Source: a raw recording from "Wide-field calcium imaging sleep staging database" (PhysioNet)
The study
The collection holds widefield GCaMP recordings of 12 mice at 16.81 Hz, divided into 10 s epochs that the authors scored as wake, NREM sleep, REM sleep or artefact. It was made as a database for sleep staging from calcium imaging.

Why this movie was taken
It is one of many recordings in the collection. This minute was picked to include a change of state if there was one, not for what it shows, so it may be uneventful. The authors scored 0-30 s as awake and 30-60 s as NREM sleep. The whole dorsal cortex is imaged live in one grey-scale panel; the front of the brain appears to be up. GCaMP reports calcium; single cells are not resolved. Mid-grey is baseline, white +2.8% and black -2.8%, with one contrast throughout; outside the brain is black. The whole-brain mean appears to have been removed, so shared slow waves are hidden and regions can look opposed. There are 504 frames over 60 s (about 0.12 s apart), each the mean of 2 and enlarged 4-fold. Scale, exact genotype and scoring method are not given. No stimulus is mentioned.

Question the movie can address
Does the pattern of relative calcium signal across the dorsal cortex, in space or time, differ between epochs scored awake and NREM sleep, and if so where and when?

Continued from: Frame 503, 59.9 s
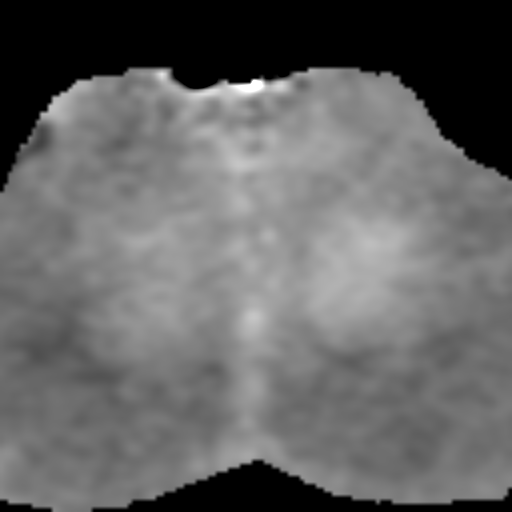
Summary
Local recurrent circuits, callosal axons and thalamic input probably link the areas of mouse dorsal cortex, so matching regions often rise and fall together; GCaMP reports their summed calcium. While the mouse was scored awake, relative activity was often weakly differentiated, with bouts centred on parietal-somatosensory cortex at 11.9, 19.5-19.9 and 23.7 s. Waking also held a brief bilateral frontal excess (8.1 s) and a sharp shift to visual cortex (15.5 s).

No abrupt switch marked 30 s. In the epochs scored NREM, activity swung more widely between frontal and posterior areas. Visual cortex surged at 35.2 and 36.6 s while frontal cortex was low from about 36 s. Frontal cortex surged at 40.5, 45.6 and 55.1-55.7 s, each time giving way within about half a second to parietal-somatosensory or visual cortex. A shorter frontal rise at 59.6 s passed back to somatosensory cortex.

Midline sinus darkening and brightening may partly mirror hidden cortex-wide rises and falls. Slow waves with staggered local recruitment would explain much of this, but blood and movement contribute too.

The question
The movie answers it partly. Within this minute, the pattern differs mainly in frontal-motor cortex and its balance with posterior areas: the frontal-visual difference varies about 1.5-2 times more in each NREM epoch than in waking. Waking excess is mostly parietal-somatosensory (11.9, 23.7 s), whereas stronger and longer frontal excess (45.6, 55.1 s), frontal lows (36-37.4, 57.3 s) and sustained sinus brightening (37.5-39.5, 41.5-43.5, 57-59.8 s) fall in NREM.

The states overlap: frontal excess and posterior shifts occur awake (8.1, 15.5 s), parietal-somatosensory patches recur in NREM (46.6 s), and the sinus darkens in both. Other recordings of this mouse do not repeat the difference reliably. In Ms8_fc1, waking seconds include bilateral frontal excess and sinus brightening of about 1 s, while its NREM shows no sustained brightening and little extra frontal-visual swing; in Ms8_fc5, strong sinus brightening lasts many seconds in waking; in Ms8_fc7, NREM has none. One transition and the removed mean therefore prevent these being called sleep markers.

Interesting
1. The midline sinus may carry an inverted trace of the subtracted global signal, because vessels lack GCaMP neurons. In NREM the frontal sinus and parietal veins share one time course, which favours a common vascular or global cause, but the posterior midline follows it poorly. The swings are mostly slower than 0.5 Hz, slower than classical NREM delta waves, and low-frequency blood-volume swings are known to grow in mouse NREM (PMC7758068). Confidence is low to moderate. Restoring the mean and adding haemoglobin reflectance and motion traces would test it.

2. Motor and somatosensory cortex may enter and leave NREM activity separately. A sharp border near them has low motor cortex in front at 37.4 and 57.3 s; at 55.1 s the contrast is reversed and the border lies somewhat farther forward. The repeated border is fairly secure; neuronal silence is a guess. Atlas registration, phase maps and laminar recordings across the border could test it.

3. One hemisphere often has the stronger frontal or somatosensory excess, at 40.5, 55.1 and 59.9 s in NREM but also at 8.1 and 23.7 s awake, so this is not specific to sleep. It could reflect uneven callosal coupling or local drive, but also optics or labelling. Confidence is low. Comparing many nights, mice and both states, then silencing callosal axons, would test it.

